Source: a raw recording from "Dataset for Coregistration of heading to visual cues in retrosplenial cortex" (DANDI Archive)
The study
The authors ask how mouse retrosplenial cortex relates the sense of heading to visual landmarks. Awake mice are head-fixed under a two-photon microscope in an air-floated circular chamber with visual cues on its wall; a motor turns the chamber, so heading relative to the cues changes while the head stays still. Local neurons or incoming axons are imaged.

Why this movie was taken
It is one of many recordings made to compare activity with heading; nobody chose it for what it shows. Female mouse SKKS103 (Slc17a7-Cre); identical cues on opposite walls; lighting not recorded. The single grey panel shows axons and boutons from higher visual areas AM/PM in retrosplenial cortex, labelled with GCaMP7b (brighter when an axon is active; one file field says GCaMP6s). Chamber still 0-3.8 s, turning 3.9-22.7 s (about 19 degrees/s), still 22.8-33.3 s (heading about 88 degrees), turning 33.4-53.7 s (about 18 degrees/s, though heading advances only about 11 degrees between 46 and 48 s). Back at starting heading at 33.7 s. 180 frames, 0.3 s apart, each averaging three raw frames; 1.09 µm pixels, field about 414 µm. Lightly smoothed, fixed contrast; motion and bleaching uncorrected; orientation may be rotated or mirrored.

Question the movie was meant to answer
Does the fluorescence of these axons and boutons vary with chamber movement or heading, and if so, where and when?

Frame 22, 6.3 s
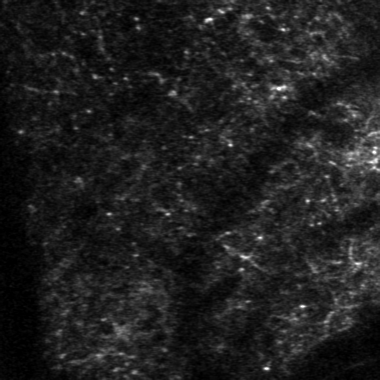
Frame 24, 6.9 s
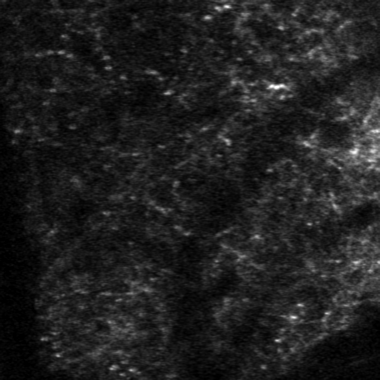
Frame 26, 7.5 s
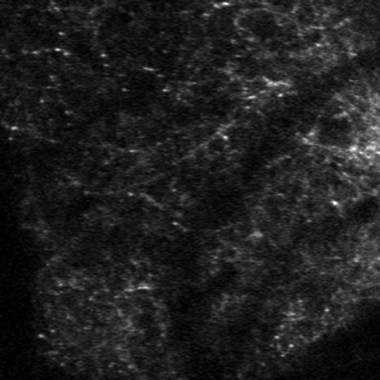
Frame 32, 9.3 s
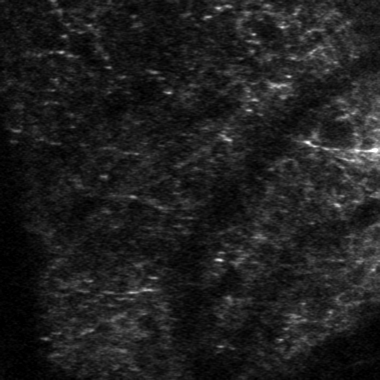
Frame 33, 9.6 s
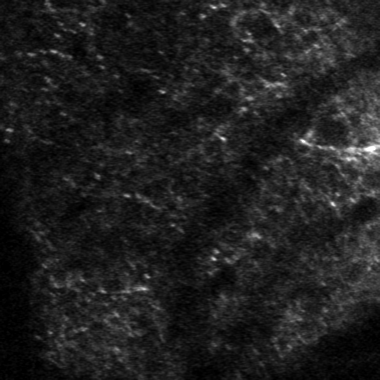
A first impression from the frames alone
This axon's strong bursts all come when the visual scene is still or nearly still. Seen: strong bursts at 0.3, 3.0, 24.9 and 30.6 s with the chamber still, and a nearly fourfold one at 48.3 s. That last one comes just as a roughly 2 s slowing of heading advance (46-48 s) ends. The rises at full turning speed (21.6 s and 51.9 s) are weaker. Notes 19-20 counted 48.3 s as a turning burst and stressed heading. Regrouped by image speed, burst size may fall with speed while heading varies (88-94 and about -11 degrees). Inference: the axon may prefer a slow or stationary image, or a quiet state, rather than a heading. It fires during a minority of the still time, so slowness alone is not sufficient. Only about seven events exist, and the grouping was made after seeing them.

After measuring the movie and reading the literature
Axon bursts mostly while the surroundings stand still
One nerve fibre from visual cortex fired four of its five strong bursts while the mouse's chamber stood still and the fifth just after a short pause, but seven events in one short clip are too few to say that stillness causes them.

The tests that would settle this could not be run: the axon is absent from the mouse's other movie, and walking, pupil, light state and raw-rate chamber speed are not in the clip. What follows concerns one axon and seven events.

The axon is real and fires sparsely. Bouton, shaft and tail brighten together, and boutons about 204 and 261 µm away follow it with correlations of 0.90 and 0.82, so they are probably branches of one axon. Focus is stable at the strong bursts, and of 400 sites only four, all on these structures, rise at all four detected onsets. The picture is a single plane, so overlap from a projection is not an issue; averaging three raw frames blurs timing by 0.3 s.

The timing is partly as described. Four of five strong bursts (0.3, 3.0, 24.9, 30.6 s) begin with the chamber still. The fifth, nearly fourfold, appears between the 48.0 and 48.3 s frames. Headings show a slowing between 46 and 48 s, then 40 degrees in two seconds, which is full speed. So it follows a pause, probably with the scene already moving, and is as large as bursts at standstill. Burst size therefore does not fall smoothly with speed. Two weak rises, at 21.6 and 51.9 s, occur during turning and are shared by the partner bouton. Overall, four of seven events begin in still time.

The link to stillness leans one way but is not established. Circular shifts give p of 0.07-0.08 for the axon's index, 0.06 for the partner, 0.09 when decay tails are removed, and 0.05 or 0.19 for counts of five or seven events. The axon was picked after the fact from the top 2.25% of sites, while the field as a whole has fewer strong onsets when still. The clip is 7% of the recording and opens in a rest, so excerpt choice may contribute. No other movie shows a population still preference (0 of 5), though each offers only 3.8 s of still time.

The image was steady before all four detected bursts, which could mean a quiet animal. But this disappears with all events, and inside still time motion is no lower before bursts than otherwise. Both rests are at 88-94 degrees, so heading is confounded too; the 48.3 s burst at about -11 degrees and silence at the matching opposite heading argue against heading alone.

The paper reports heading tuning of these axons and, in the parts read, nothing on rests or speed. The nearest known result is running-suppressed cells in AM and PM (PMC8967903). I judge chance plus selection most likely. Cause is untested.

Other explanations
1. Quiet behavioural state (less walking or arousal), about 17%. For: low image motion before all 4 detected onsets, including 48.0-48.3 s. Against: vanishes with all events (p 0.35); within still time motion is not lower before bursts; 45 of 49 still frames are quiet versus 14 of 131 turning frames, so state and stillness are not separable. Image motion is only a proxy for walking.
2. Preference for a slow or stationary image (low-pass speed tuning), about 11%. For: 4 of 5 strong bursts at 0 deg/s. Against: the fifth is as large and starts once average speed is about 20 deg/s; most still time has no onset. Visual only if lights were on, which is not recorded.
3. Heading or view near 88-94 degrees, about 12%. Both rests are parked there, so heading and stillness are confounded. For: weak rise at 21.6-22.2 s as heading nears 66-78 degrees. Against: 48.3 s at about -11 degrees; no burst at the visually equivalent -92 degrees on either lap (19-21 counts); none at -11 degrees on lap 1.
4. Event at the pause itself (stop, restart or visuomotor mismatch), about 4%. Fits 48.3 s only; 24.9 s is 2.1 s after the stop, and 3.0 and 30.6 s precede restarts.
5. Focus or motion artefact, about 2%. Against: local focus 0.80-0.90 across the bursts, other fibres do not follow, distant boutons do. The pictures are single-plane averages, not projections; averaging three raw frames blurs onsets by 0.3 s, which can misplace the 48.3 s onset relative to the restart but cannot create bursts.
6. Excerpt choice. The clip is 540 of 7550 raw frames and opens inside a rest, so the share of bursts in still time could be peculiar to this 7% of the recording. It adds to explanation one.
7. Light switching during a rest, about 1%. The paper switches lights in rests; dark corners show no clear step, which would not detect every change.

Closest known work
Nearest: PMC8967903 (opened): many AM and PM cells correlate negatively with running, the average being negative during visual stimuli. Same: a source area where activity can rise in quiet. Differs: somata, measured running, no axons in retrosplenial cortex. Left as new: only that such a signal might reach retrosplenial cortex in an AM/PM axon, which one axon does not show.
PMC7438634 (opened): 17.1% of retrosplenial excitatory neurons are negatively correlated with running in darkness. Same target region; local somata, not visual-area axons.
PMC12796763 (opened): low-pass visual-speed tuning with a 0 deg/s stimulus; about 6% of tuning curves in AM. Differs: spikes, moving dots, no projection identity.
PMC8823706 (abstract in search only): angular head velocity coding in retrosplenial cortex, vestibular dominated.
PMC10082791 (source, opened): same axon class, heading tuning only.

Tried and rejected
Defocus or drift as cause of the bursts; the 51.9 s rise as a motion artefact (the partner bouton shares it); stillness as a field-wide driver (onset rates lower when still); repeat in the same mouse's other movie (axon not in plane); population still preference in five other movies (none beyond null; the detector found no onsets in the thalamic movie, so its onset count is uninformative); lights visible in dark-corner background (no clear step); field-wide synchrony (7-11 ROIs rise at the three later onsets, as in 10-23% of frames); quiet image as an extra predictor inside still time (no). One population script ran out of memory and was rerun.

